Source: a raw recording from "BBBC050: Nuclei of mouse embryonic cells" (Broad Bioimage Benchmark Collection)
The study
A collection of 3D fluorescence time-lapses of 15 live preimplantation mouse embryos, described as imaged from the fertilized egg towards the blastocyst and published as a nucleus segmentation benchmark. Eleven embryos carry H2B-mRFP1 and four H2B-mCherry; "train" names the H2B-mRFP1 set, not a treatment.

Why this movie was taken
It is one embryo of that set, not chosen for any event; no treatment or stimulus is recorded. Grey is histone H2B-mRFP1, which marks chromatin, including that of any polar bodies; cell outlines are not labelled. IX71 microscope, 20x oil lens. One panel, 98 x 102 µm, 0.2 µm per pixel (0.8 µm raw, enlarged 4x). Each frame is a maximum projection of 51 planes 1.75 µm apart, so nuclei at different depths can overlap. There are 11 frames, 8 h 20 min apart, from 0 to 83 h 20 min after imaging began (inferred times); time since fertilization is unknown. Only every 50th stack is archived, so whole divisions and movements can fall between frames and single nuclei cannot be tracked reliably. Contrast is fixed, gamma 0.55, and the brightest spots clip; light smoothing, no registration or bleaching correction.

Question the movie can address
How do the number, size, brightness and arrangement of labelled chromatin bodies compare from frame to frame?

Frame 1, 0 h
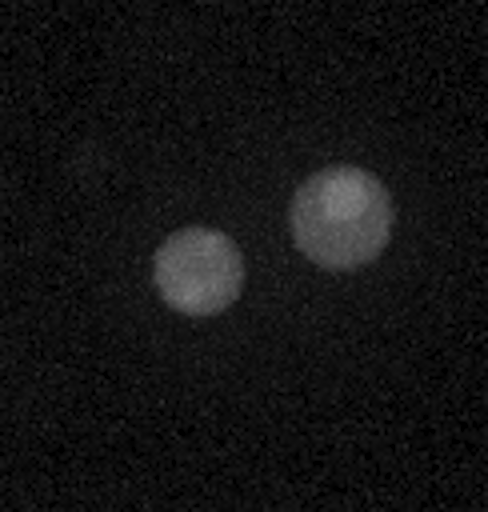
A preimplantation mouse embryo starts as one large egg cell with a maternal and a paternal pronucleus, plus polar bodies left over from meiosis. In mouse embryos generally, the pronuclei replicate their DNA, move toward the centre, and lose their envelopes as the chromosomes join for the first division. Cleavage then divides the cytoplasm without growth into more, smaller cells, which later compact and form a blastocyst of trophectoderm and inner cell mass around a cavity. H2B-mRFP1 is built into nucleosomes, so this untreated embryo reports how its chromatin is divided and packaged; membranes, fate and cavity can only be inferred.

The embryo now holds two large, round interphase nuclei, about 18 and 21 µm across, their edges some 10 µm apart in projection. Their dim, diffuse H2B signal and smooth edges indicate decondensed chromatin within intact nuclei, with no mitotic chromosomes. Their size, inequality and spacing fit a zygote before its pronuclei meet, the larger probably paternal, although a two-cell embryo cannot be excluded without cell outlines.

The larger nucleus contains a round body 8–9 µm wide with about twice the surrounding H2B signal. It is probably the nucleolus precursor body: zygote pronuclei usually fuse theirs into one large sphere (PMC6101414), and overexpressed H2B can be held in nucleoli in other cells (PMC6165600). Three sibling embryos show the same body in their larger pronucleus, so a polar body that happens to overlie it is unlikely, although dense chromatin around the body could contribute.

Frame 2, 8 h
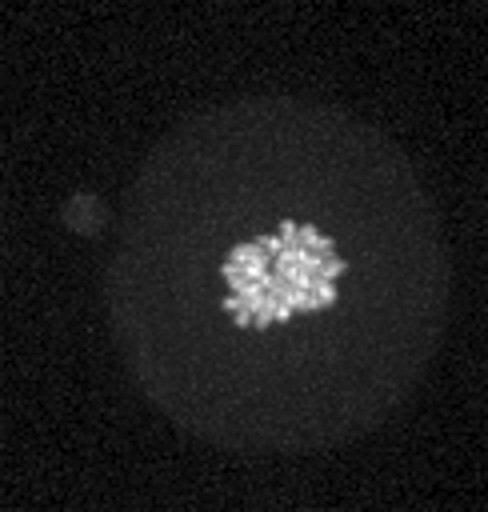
The zygote has entered its first mitosis: both pronuclear envelopes have broken down, and the two parental genomes have condensed into one central cluster of chromosomes, about 25 by 22 µm. Short, bright H2B-rich arms project from its edge, and no flat plate has formed, which fits prometaphase, although a metaphase plate seen end-on could look similar. The cluster is partly split by a dark cleft, so the parental sets may still be incompletely mixed. In other mouse zygotes, each set first builds its own spindle before the two align (reviewed in PMC8563290), but no spindle is labelled here.

Unbound H2B, probably released from the pronuclei together with newly made reporter, now faintly fills a single cell about 70 µm across. This settles the earlier doubt: the embryo was a zygote, not two-cell. The dim, 9 µm body just outside it is probably a polar body. It is dimmer than either pronucleus was, so it could not have produced the bright patch in the larger one. That patch is gone, as expected if it was a nucleolus precursor body dispersing at envelope breakdown.

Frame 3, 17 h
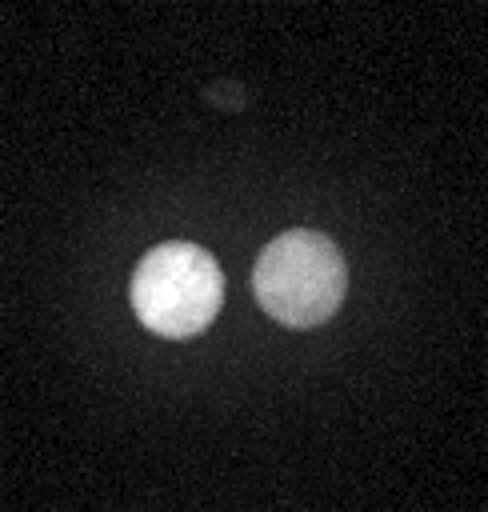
The embryo has completed its first chromosome segregation: the single prometaphase cluster has given rise to two round interphase nuclei, each about 20 µm across. Their smooth edges show that the chromatin has decondensed inside new envelopes, and their near-equal size fits sister nuclei better than the unequal pronuclei. This is most likely the two-cell stage, though cytokinesis is inferred, since no cell boundary is labelled. Anaphase itself fell between frames.

The cytoplasmic haze that outlined the zygote has largely faded while both nuclei are much brighter than the pronuclei were, so H2B has probably been re-imported and newly made reporter added. One nucleus is clearly brighter, with dense, partly clipped patches. Depth or unequal H2B loading could explain this; the one visible polar body is more than ten times dimmer than either nucleus, so an overlying body of that kind could not. In mouse two-cell embryos generally, a long G2 accompanies major genome activation, which this marker cannot report.

The faint body now lies elsewhere around the embryo, so the embryo probably rotated or the polar body shifted.

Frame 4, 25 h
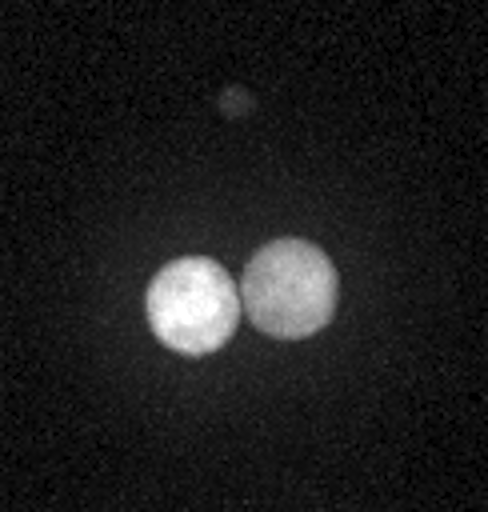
The embryo is still in its long two-cell interphase. Two smooth, round nuclei about 20 µm across persist 8 h 20 min later, with no condensed chromosomes and no further division. Mouse two-cell embryos generally spend most of this roughly 20 h cycle in G2, after a short S phase, so replication is probably complete, although H2B cannot confirm it.

The nuclei now nearly touch in projection, their centres about 20 µm apart instead of 25 µm. They may have moved toward the boundary between the sister cells, or the embryo may have tilted so that one nucleus lies deeper. The probable polar body, now rounder, has barely shifted, but it lies to the side of the line joining the nuclei, so tilt about an axis near it remains possible.

The brightness difference persists almost unchanged, so it is not momentary. The dense patch moved with the brighter nucleus but changed shape, and it far outshines the visible polar body, so it most likely belongs to that nucleus's own chromatin.

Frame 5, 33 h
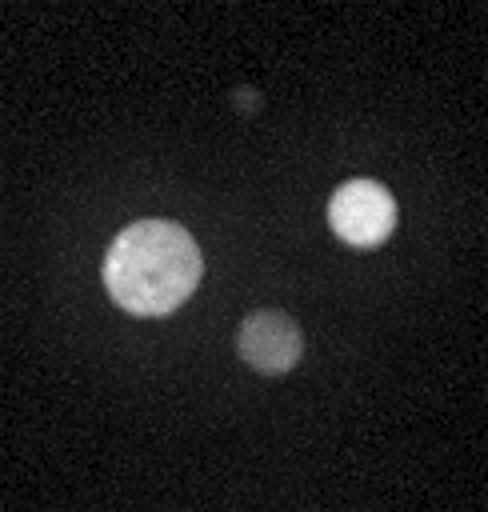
The embryo has begun its second cleavage, but asynchronously: one two-cell nucleus has divided while its sister has not. Two new interphase nuclei, each about 14 µm across, now lie beside a single nucleus still about 20 µm wide, so this is most likely a three-cell embryo, although a fourth nucleus could be hidden in projection. Mitosis itself fell between frames. Mouse blastomeres commonly divide out of step at this stage. Each small nucleus has roughly a third of the large one's volume, as expected when chromatin is shared out and re-enclosed within a smaller cell.

The large nucleus shows a few bright edge foci and a small dark spot, perhaps heterochromatin and a nucleolar region, but no mitotic chromosomes. Which earlier nucleus it was is uncertain.

The two small nuclei are probably sisters with similar histone content, yet one is much dimmer. Depth probably explains this, making it a stronger candidate for the earlier brightness difference too. The probable polar body has barely moved, arguing against large in-plane rotation.

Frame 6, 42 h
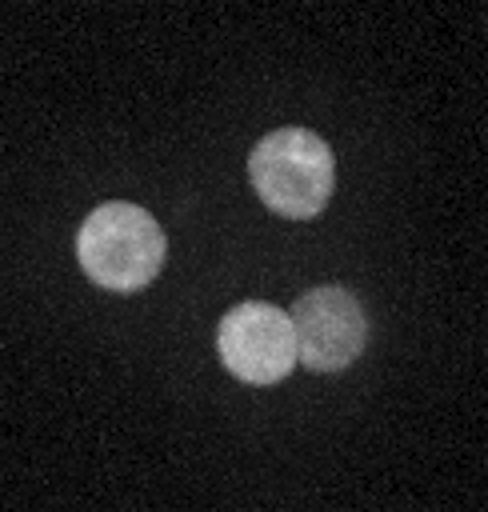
The embryo has completed its second cleavage round: the lagging 20 µm nucleus is gone and four interphase nuclei are present, so this is most likely the four-cell stage. The count supports the earlier three-cell reading. The late mitosis fell between frames, so the lag between the sister cells cannot be timed.

All four nuclei are about 16–18 µm across, larger than the 14 µm pair at 33 h. If those two persist among the four, they have grown through protein import, further decondensation and probably DNA replication. Looser chromatin would also explain why no nucleus is as bright as the brighter small one was, although depth may contribute. Dark areas within two nuclei are probably nucleolar regions, and the bright patch in one is probably heterochromatin, since the polar body seen earlier was far too dim to show over a nucleus.

Two nuclei partly overlap, so they probably lie at different depths, consistent with the tetrahedral packing common in mouse four-cell embryos. Sister pairs cannot be assigned. The probable polar body is no longer distinct; it may have shifted, faded or become hidden.

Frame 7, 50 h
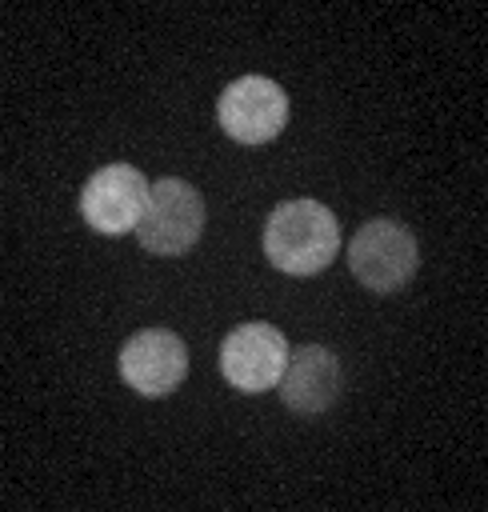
The embryo has completed its third cleavage round: four nuclei have become eight, most likely the eight-cell stage. All are round, smooth-edged interphase nuclei, so every blastomere apparently divided and rebuilt its envelopes within this interval. The lag seen in the second cleavage has not left a mixed count here, but this sampling cannot show how closely the divisions coincided.

The nuclei are now about 13–16 µm across, down from 16–18 µm. Each has roughly half its predecessor's volume, so total nuclear volume has changed little, as expected when a fixed cytoplasm is split among smaller cells. The larger nucleus with a dark, probably nucleolar, region may be further into interphase.

Three nuclei are dimmer, two of them overlapped by brighter ones, so depth probably explains much of the difference and the blastomeres likely occupy several levels. The nuclei are also spread more widely. Mouse embryos generally compact and begin to polarize at the eight-cell stage, but without membrane labels neither can be assessed.

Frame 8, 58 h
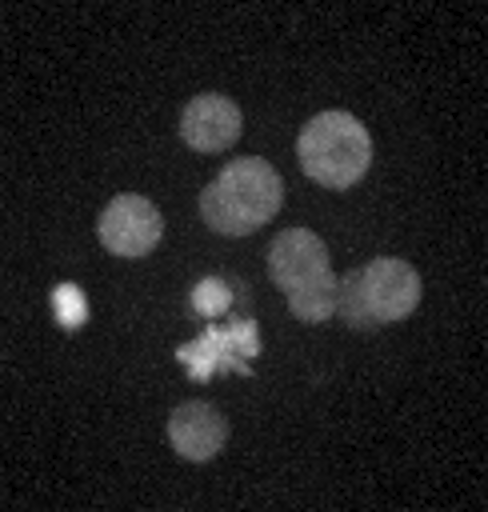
The embryo is partway through its fourth cleavage round, and its blastomeres are dividing out of step. One cell is in mitosis: its condensed chromosomes form a jagged cluster about 17 by 13 µm, with projecting arms and no flat plate, which fits prometaphase. Two small, dense bodies, about 8 µm and 7.5 by 10 µm, are probably sister chromatin sets. They lie roughly 29 µm apart, so if they are sisters they are late in telophase and already in separate daughter cells; a sibling embryo shows a similar dense pair only about 10 µm apart. They also differ in brightness, so a shrunken, dying nucleus remains possible, but the polar body seen earlier was far dimmer than either.

Ten smooth interphase nuclei can be counted, mostly 12–13 µm across, with perhaps an eleventh, very faint one behind one dense body. One or two near 14–15 µm may not have divided yet. If four or five of the eight cells have finished, one has just segregated, one is in prometaphase and the rest are waiting, the count fits 13 or 14 cells, though overlap could hide others.

The interphase nuclei are dimmer than at 50 h. Sharing H2B between daughters, slower reporter synthesis, bleaching or depth could contribute, while condensation explains the brighter mitotic chromatin.

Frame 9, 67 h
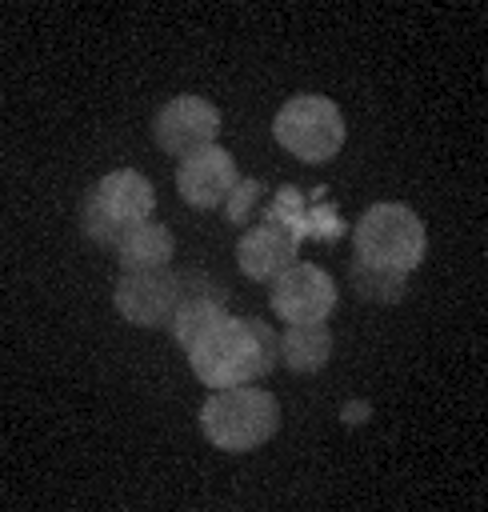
The embryo has probably completed its fourth cleavage round and may be entering its fifth. About 16 or 17 interphase nuclei can now be counted, though overlap makes this uncertain. The total suggests a morula of roughly 16 to 18 cells. Most nuclei are about 10–14 µm across and overlap at several depths; in mouse embryos generally, divisions at this stage place the first cells inside, but position alone cannot show that here.

One cell is in mitosis, its ragged chromosome cluster about 14 by 11 µm. A separate 3–4 µm fragment could be unaligned chromosomes in prometaphase, although a dying nucleus could also fragment.

The two dense bodies of 58 h are no longer there as bright bodies, which favours sister sets that have since decondensed. The two small, dim bodies now present could be polar bodies, nuclear fragments or faded versions of them.

This mitotic cluster is dimmer than the last, so decondensation alone cannot explain the fading; H2B dilution, bleaching or depth probably contributes.

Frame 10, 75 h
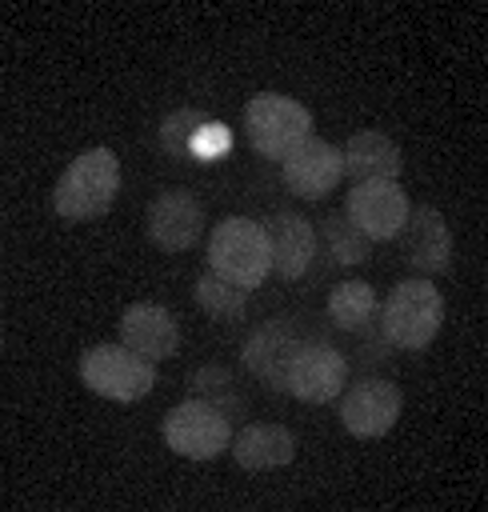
The embryo is partway through its fifth cleavage round. About 21 to 24 interphase nuclei can now be counted, up from 16 or 17, though faint overlaps leave this uncertain. This is short of 32, so some cells have divided and others probably have not. The ragged mitotic cluster is gone, so that cell has probably divided.

The nuclei now spread across about 80 µm, up from 70 µm, and several outer ones are oval. This fits outer cells flattening as a morula becomes an early blastocyst, but neither a cavity nor trophectoderm can be identified without membrane or fate labels.

A compact, clipped body about 8–9 µm wide has appeared near the edge. Its smooth outline and lack of arms favour a shrunken, dying nucleus, though a mitotic plate remains possible. A polar body is unlikely: nothing this bright was present at 67 h, and the body taken for a polar body earlier was more than ten times dimmer. It far outshines the 67 h mitotic cluster, but allowing for its small size it holds roughly as much H2B as one interphase neighbour, so tight packing alone could explain its brightness. The other nuclei have dimmed again, probably through dilution, bleaching or depth.

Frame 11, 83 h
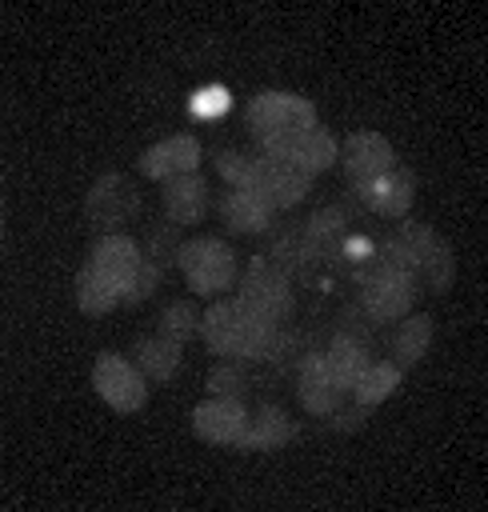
The embryo has largely completed its fifth cleavage round: roughly 30 interphase nuclei can now be counted, up from 21 to 24, suggesting a count near 32 cells, though merged outlines make this uncertain. Many nuclei are only about 9–11 µm across, as expected when daughters share chromatin and cytoplasm, and no clear mitotic cluster remains. They are dimmer again, consistent with H2B dilution, bleaching or depth.

The nuclei still span only about 75 µm, so the embryo has not visibly expanded. This gives no added support for a growing blastocoel, though a small cavity could be hidden. Two sibling embryos at the same time point have a wider shell with flattened nuclei at its rim, which is how an expanding blastocyst looks with this label.

The bright, compact body persists and now lies outside the nuclear ring, about 8 µm farther out. Eight hours without change argues against a mitotic plate and favours the condensed nucleus of an excluded, dying cell; the polar body seen earlier was far too dim to be this one. Three new dense bodies, about 2.5–5.5 µm wide, may be apoptotic fragments, since mouse blastocysts lose some cells by apoptosis, mainly in the inner cell mass (PMC4409078), but micronuclei remain possible.

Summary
Mouse preimplantation embryos divide a fixed egg cytoplasm into smaller cells, and each cycle condenses, shares and re-encloses the chromatin. This embryo began as a zygote with two unequal, decondensed pronuclei, the larger containing an H2B-rich body that is probably its nucleolus precursor body (0 h). By 8 h their envelopes had broken down, that body was gone and the parental genomes formed one prometaphase-like cluster, while free H2B filled a single cell. Two interphase nuclei followed (17 h) and persisted (25 h). Second cleavage was staggered, with three nuclei at 33 h and four at 42 h. There were eight at 50 h, roughly 13 or 14 cells with mitosis under way at 58 h, 16 or 17 interphase nuclei plus a mitotic cluster at 67 h, 21–24 nuclei at 75 h and about 30 at 83 h. Nuclei shrank from about 20 to 9–11 µm. Bright, compact bodies at 75–83 h probably include dying nuclei. Most mitoses fell between frames. The embryo probably reached the morula-to-early-blastocyst period, but compaction, a cavity and cell fates were not visible.

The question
The movie answers this partly. Number is clear through 50 h: two pronuclei, one mitotic cluster, then two, two, three, four and eight nuclei. From 58 h overlap makes counts approximate. Size is fairly clear: diameters were 18–21 µm at 0 h, about 20 µm at 17–25 h, 16–18 µm at 42 h, 13–16 µm at 50 h and 9–11 µm for many nuclei at 83 h. Interphase nuclei brightened strongly from 0 to 17–25 h and then dimmed, while mitotic and compact chromatin stood out, but dilution, bleaching and depth cannot be separated. Nuclei went from a close pair (25 h) to a crowded, roughly 75–80 µm assembly (75–83 h); their depth order and lineage remain unresolved.

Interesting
Total nuclear volume probably rose over the movie, though little from 42 to 50 h. Treating nuclei as spheres gives roughly 5,500–8,000 µm³ at 0–25 h depending on where the edge is set, 10,000–12,500 at 42–50 h and perhaps 15,000 at 83 h. This agrees with a 3D study in which the nuclear-to-cytoplasmic ratio rose progressively through mouse preimplantation development (PMC4913252). Confidence for this embryo is moderate, since cell-cycle phase and overlap matter; 3D segmentation with a membrane marker would test it.

Division was out of step by 33 h. One blastomere may have cycled faster, possibly influencing its descendants' positions or fates. I am fairly sure of the asynchrony, but not of any consequence. Full-rate lineage tracking with later CDX2 and NANOG staining would test this.

A very bright, compact body appeared by 75 h and lay outside the nuclear ring at 83 h, when smaller dense bodies were also present. I favour an excluded, dying cell: nothing so bright was present at 67 h, and the probable polar body seen at 8–33 h was more than ten times dimmer. The intermediate stacks, with caspase or TUNEL labelling in comparable embryos, could decide.

